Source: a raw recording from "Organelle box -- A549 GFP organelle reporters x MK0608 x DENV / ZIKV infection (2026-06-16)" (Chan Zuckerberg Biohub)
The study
Live A549 human lung adenocarcinoma cells, each well with one GFP organelle marker and one mCherry virus reporter, are filmed uninfected or infected with dengue or Zika virus, with MK-0608 (an inhibitor of viral genome replication) or its solvent DMSO.

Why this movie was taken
It is one of 16 fields of well C4 (Zika virus, DMSO); the collection allows comparison with uninfected and MK-0608 (30 uM) wells. Fields of one well may overlap and are not independent replicates. Top left: GFP-SEC61B (endoplasmic reticulum), maximum projection that may not span the cells' whole depth. Top right: label-free phase, one plane. Bottom left: mCherry pAL17, a ZIKV translocation sensor; from general knowledge, not the record, such sensors are anchored in the endoplasmic reticulum and enter the nucleus once cut by the viral protease. Bottom right: merge, GFP green, mCherry magenta. Four frames, at 0, 6, 12 and 18 h after the first; filming began a few hours after virus was added, dose not given. Cells can move, divide or detach unseen between frames. 0.353 µm per pixel; gamma 0.7, fixed contrast, brightest parts can saturate; no bleaching, drift or focus correction.

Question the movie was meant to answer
Do the distribution of the sensor, the endoplasmic reticulum marker and the cells' appearance change over 18 h in this Zika virus, DMSO well, and if so how and in which cells?

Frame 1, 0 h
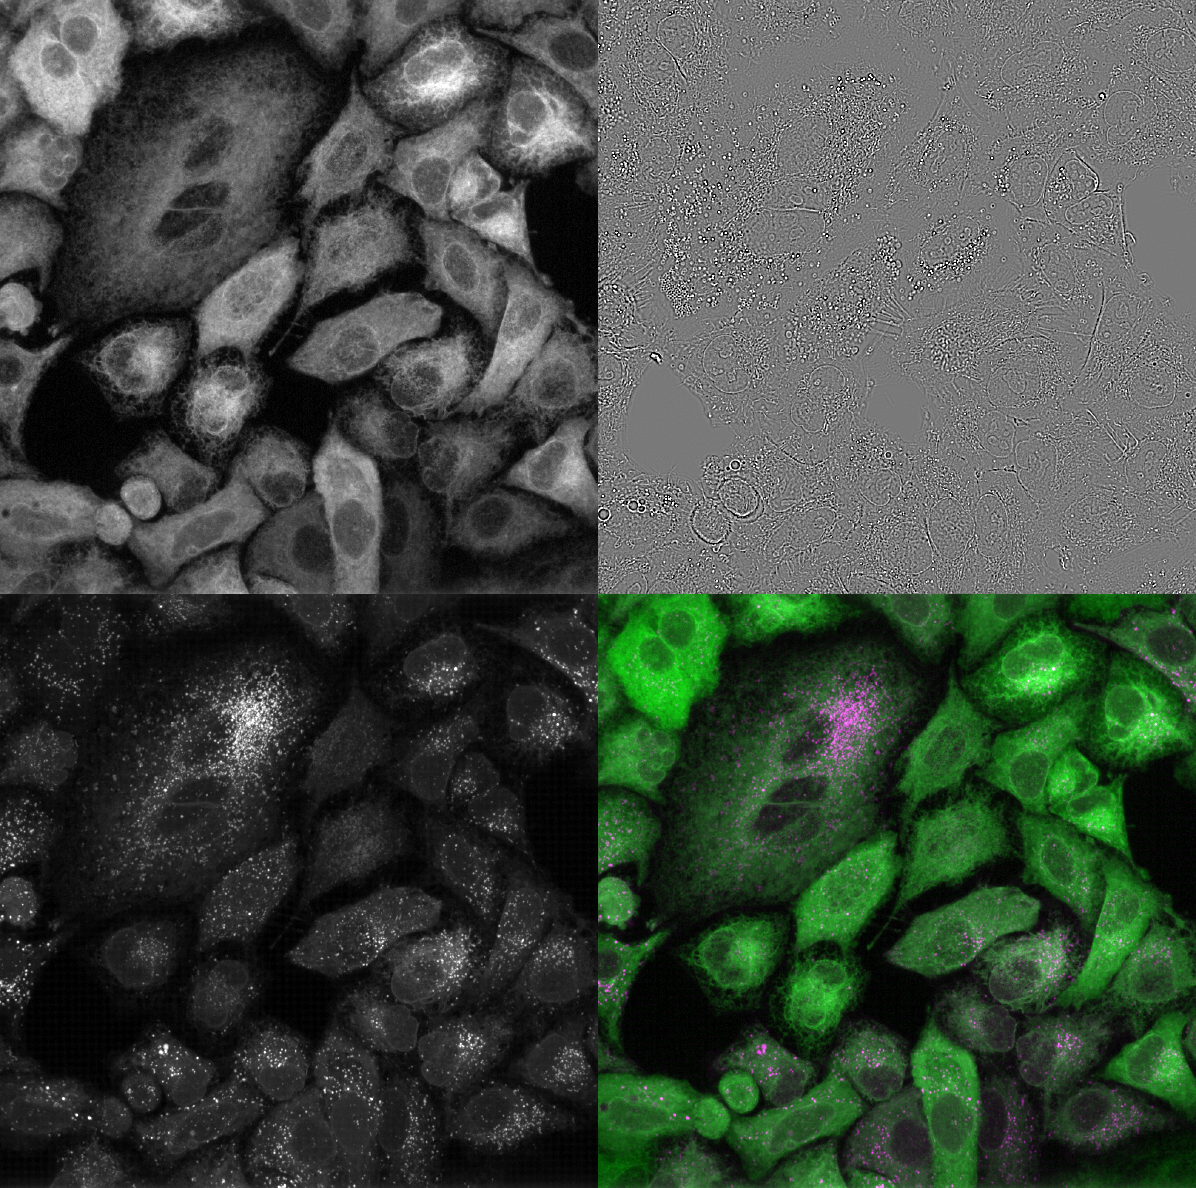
Zika virus builds its replication machinery from the host cell's endoplasmic reticulum (ER). In other work, its RNA is translated there into one polyprotein, which viral NS2B-NS3 and host proteases cut, and the membranes are then remodelled into replication compartments. SEC61B, part of the ER protein-import channel, maps that membrane in these A549 cells. The sensor is probably tethered to it until viral protease frees the mCherry to enter the nucleus, so a nuclear signal would report protease activity; DMSO leaves replication uninhibited.

A few hours after virus addition, no nucleus clearly stands out with sensor, so few if any cells show substantial cleavage yet. The sensor gives a faint signal through the cell bodies, with some nuclear rims, plus many puncta, which may be mCherry accumulated in lysosomes or sensor aggregates. The ER forms nuclear envelopes and lacy peripheral networks. Several cells concentrate it beside the nucleus, which could be early viral remodelling or simply greater cell thickness there.

The population is already varied: one giant, spread cell has more than one nucleus, dense sensor puncta beside one of them, and an ER-marked line crossing another, probably an envelope fold. A few small, rounded cells may be dividing or dying. Infection cannot be assigned to individual cells yet.

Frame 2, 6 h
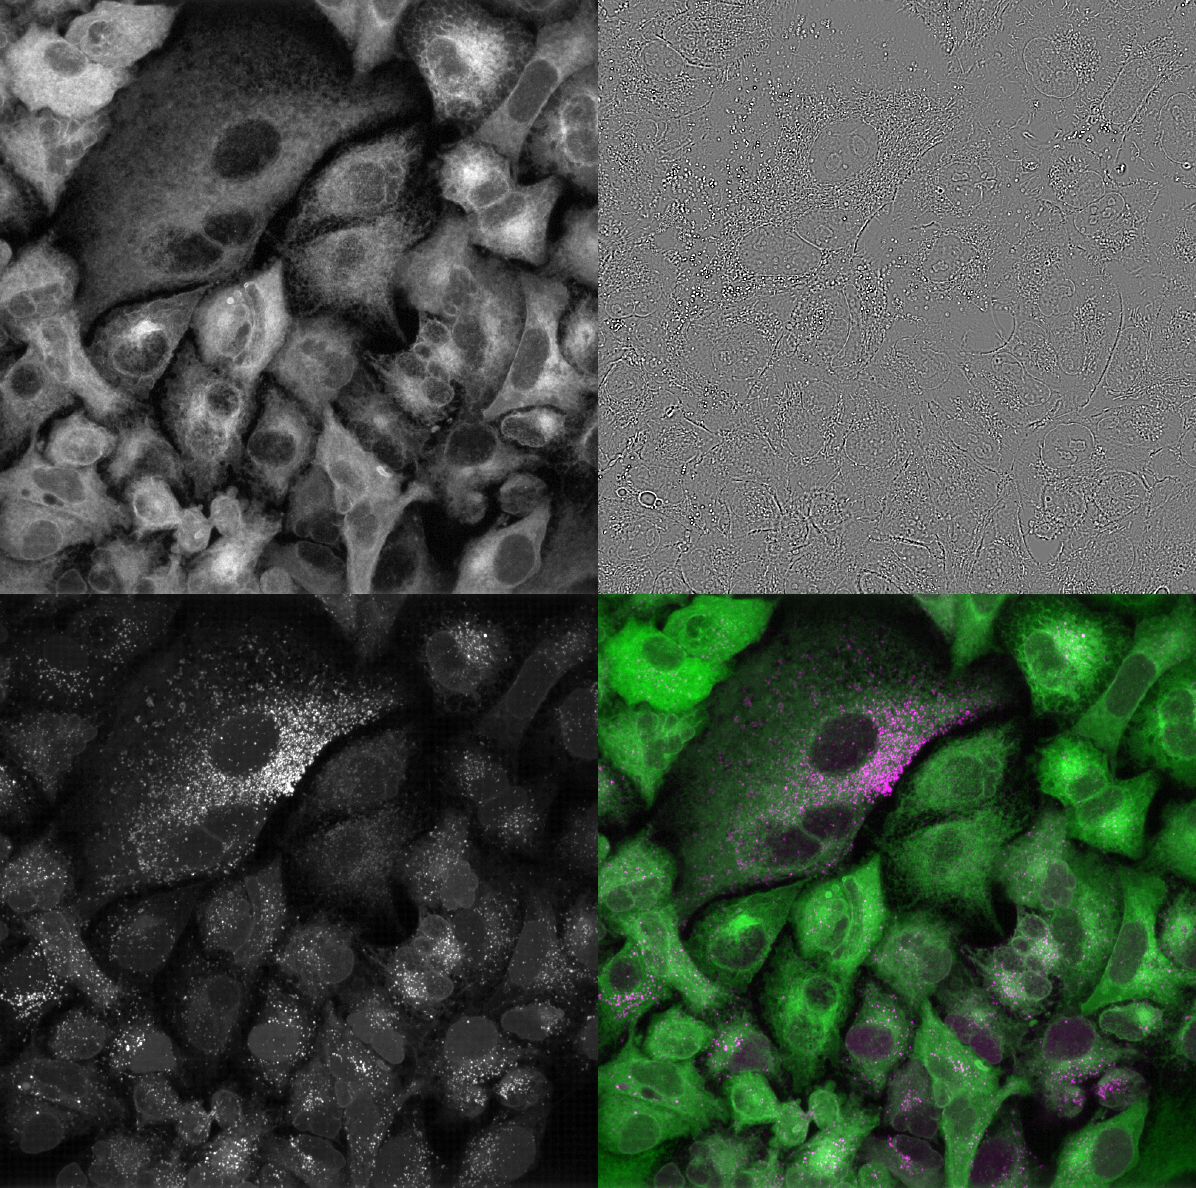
Viral protease has probably begun cutting the sensor in a subset of cells. Diffuse mCherry now modestly fills several nuclei, mostly in the crowded lower part of the field, and exceeds the signal in the surrounding cytoplasm, whereas no nucleus clearly stood out at 0 h. The smooth fill fits freed, imported mCherry rather than puncta lying over the nucleus. In a related ER-anchored reporter, dengue infection moved the signal into nuclei from about 8 h after infection, and mock infection did not (PMC9640912). Many neighbours show little or no nuclear gain, so infection or its timing probably differs between cells. Uninfected fields show no comparable group of filled nuclei at this time, which argues against leakage of uncut sensor.

No ER change consistently marks these cells. One cell has several ER-outlined nuclear lobes, possibly after abnormal division; uninfected A549 cells also sometimes have lobed nuclei, so this alone does not mark infection.

The giant cell's puncta have gathered along one edge while its nuclei stay dark, so it shows no clear cleavage. Its ER-marked line now looks more like the boundary between two nuclei or lobes than a fold. Neighbouring cells have largely filled the gaps by spreading, migration or division.

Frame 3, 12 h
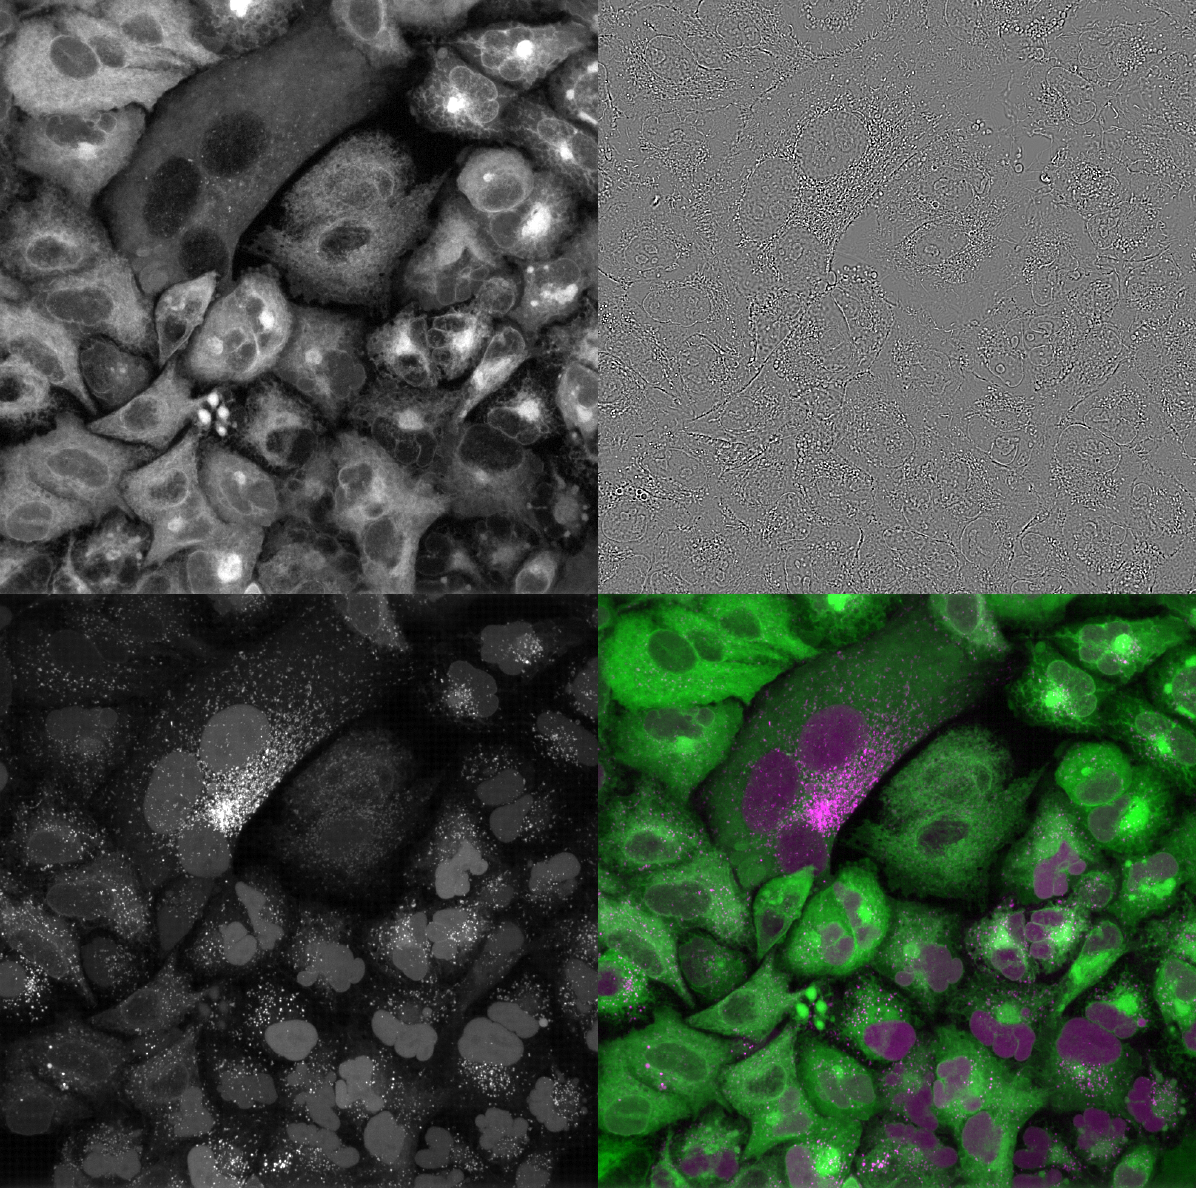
Zika protease activity has probably become detectable in much of the population, with ER remodelling now conspicuous alongside it. Freed mCherry fills many more nuclei, while the cytoplasmic haze and nuclear rims fade in those cells, as expected if tethered sensor is consumed; the puncta persist. All three of the giant cell's nuclei have risen about two- to threefold since 6 h, and their separation confirms that the earlier line divided two nuclei.

Many cells now gather SEC61B into a compact mass beside the nucleus, a few also carry small globules or rings, and nuclei are often indented or lobed around the mass. In Zika-infected astrocytoma cells, the ER likewise condenses into one microtubule-associated body that presses the nucleus into a bean shape (PMC8699624). The cell with lobed nuclei at 6 h has apparently given way to two adjoining cells, so abnormal division remains possible there.

The two signs do not match perfectly: the giant cell lacks a SEC61B mass, and some cells with masses show only modest nuclear sensor, so neither sign has a fixed lead. Several neighbours, including two beside the giant cell, keep spread, lacy ER and little nuclear mCherry, so are probably uninfected or at an earlier stage. A cluster of round, SEC61B-rich bodies probably marks a fragmented dying cell, cause unknown.

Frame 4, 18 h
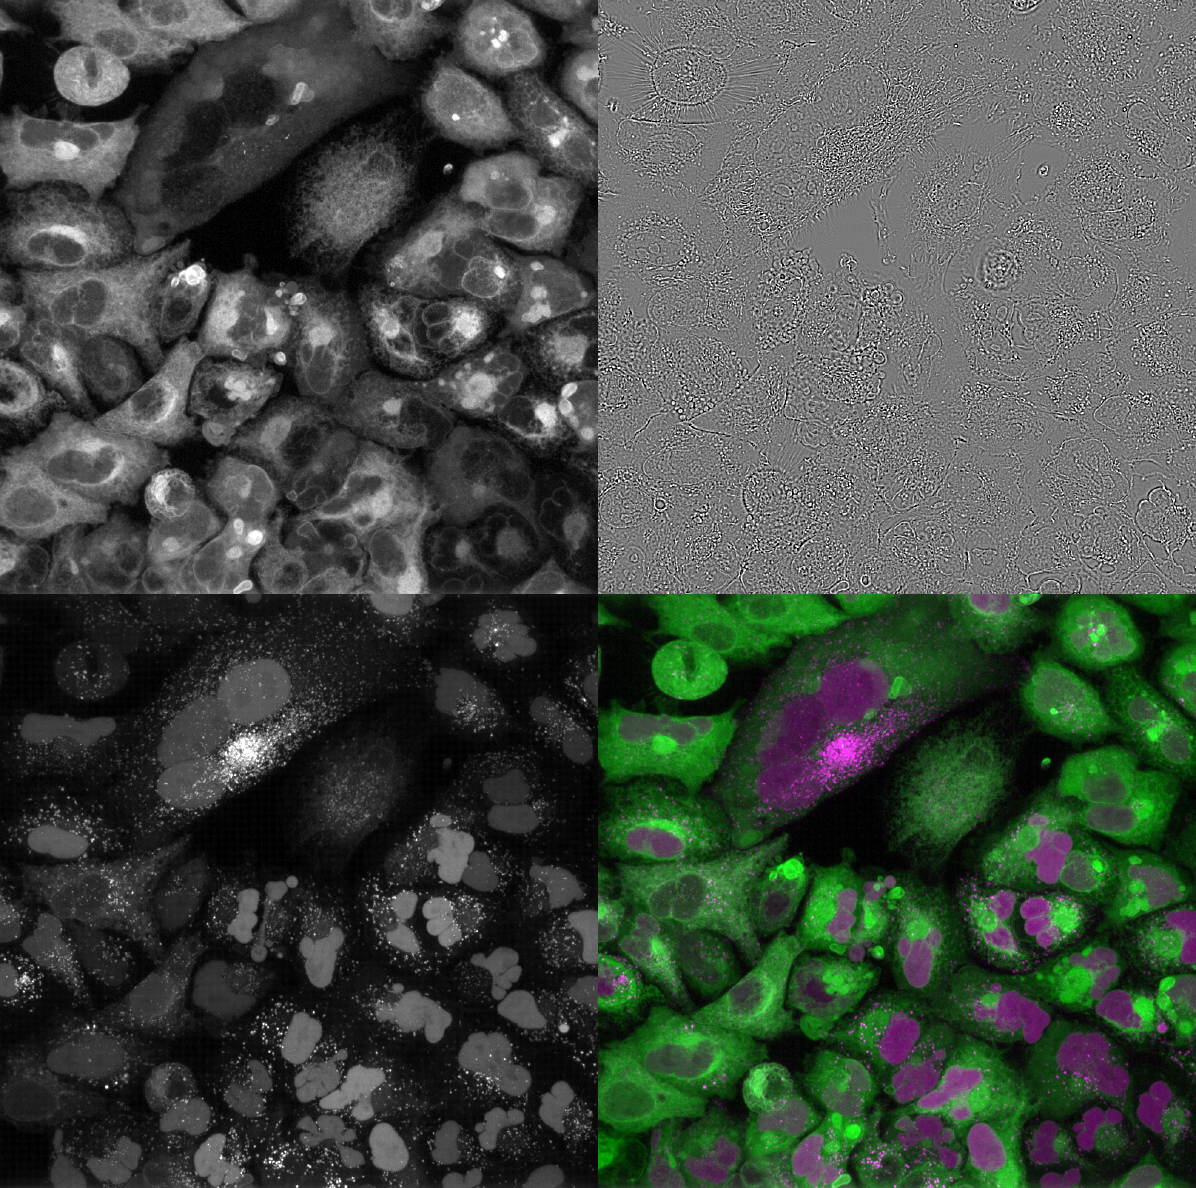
Zika protease activity has probably become detectable in further cells, while some already affected cells are deteriorating. Freed mCherry has risen in several nuclei left of and below the giant cell that were faint at 12 h, and many filled nuclei have brightened further against a depleted cytoplasm. At least one newly filled nucleus already lay indented beside a SEC61B mass at 12 h, so ER remodelling can be obvious before strong sensor release.

More cells now carry multiple SEC61B globules or hollow bodies, probably reorganised or swollen ER. A lobed-nucleus cell pair below the giant cell is shedding rounded bodies, some carrying mCherry, and phase shows blebs and vesicles there, which suggests blebbing and possible death. The giant cell has narrowed and keeps its sensor-filled nuclei; it still has no large compact mass, but a few hollow SEC61B bodies now lie beside its nuclei.

Of its two spread, lacy neighbours, only one can still be recognised. That cell shows no clear nuclear sensor, and the other has moved, detached or died unseen. Near the giant cell, a rounded cell with radiating retraction fibres excludes SEC61B from a central bar, probably its metaphase chromosomes: division continues. Uninfected fields at this time lack the crowd of sensor-filled nuclei and compact SEC61B masses, so both changes depend on infection; death of individual cells is less surely viral.

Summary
Zika translates its genome on host ER, and the resulting viral protease should free the ER-anchored sensor to enter nuclei. Replication also reorganises ER membranes in other work. At 0 h, no nucleus clearly stood out with sensor, and most ER was spread or lacy. By 6 h, diffuse mCherry modestly filled a subset of nuclei, mainly in the crowded lower region. By 12 h, many more were filled, including all three in the giant cell, and the cytoplasmic haze and nuclear rims faded in such cells; SEC61B formed compact masses beside indented or lobed nuclei, with a few globules. By 18 h, further nuclei had gained sensor, more cells carried globules or hollow ER bodies, and a few were rounding or shedding bodies. The order varied: some cells had an ER mass before strong nuclear sensor, and the giant cell had sensor without a large mass. Other cells stayed sensor-poor and one was apparently in metaphase. Six-hour gaps cannot separate viral spread from staggered onset after the first inoculation.

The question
Yes, all three changed, in many but not all cells. Nuclear sensor appeared in a subset at 6 h and in many more at 12 and 18 h. SEC61B condensed beside deformed nuclei, most clearly at 12 and 18 h. Changes in cell appearance were less consistent: SEC61B, mCherry and phase show blebs or rounded bodies near a lobed-nucleus pair at 18 h. Several spread cells changed little. Uninfected fields, with DMSO or MK-0608, stayed largely without filled nuclei and compact ER masses through 18 h, so both changes depend on infection. Some uninfected nuclei are lobed too, so nuclear shape alone does not identify infection. In one Zika field with MK-0608, filled nuclei and ER masses still appeared but later, sparse at 12 h and widespread by 18 h. That suggests delay rather than a full block, though one field per condition cannot establish it. Which cells were infected is only partly answered, because tracking is incomplete and no independent infection marker is present.

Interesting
1. The giant cell's three nuclei all gained sensor between 6 and 12 h, without a large ER mass; small hollow SEC61B bodies came later. A shared cytoplasm could supply freed mCherry to every nucleus, while its size or low SEC61B signal could limit or hide condensation. The joint gain is clear, the explanation uncertain. Compare multinucleate and mononucleate cells by faster imaging with NS3 and double-stranded RNA staining.

2. Compact SEC61B masses could be replication compartments, which in other work cluster with modified ER at the microtubule-organising centre of Zika-infected A549 cells inside a vimentin cage (PMC13288479). The globules and hollow bodies, already present in a few cells at 12 h and commoner at 18 h, could be swollen ER or stacked ER promoted by the tagged protein. The tag alone is not enough for the masses, because uninfected cells carry it too and lack them. I am confident of the population change, not of conversion within each cell. Electron microscopy and untagged ER markers would distinguish these.

3. Nuclei often curved or lobed around ER masses, suggesting mechanical deformation by ER and cytoskeleton, as in the bean-shaped nuclei beside Zika compartments in astrocytoma cells (PMC8699624); abnormal division could also contribute. The association is fairly clear, causation is not. Live chromatin, lamin and microtubule imaging, with brief cytoskeletal perturbation after infection, could test it.

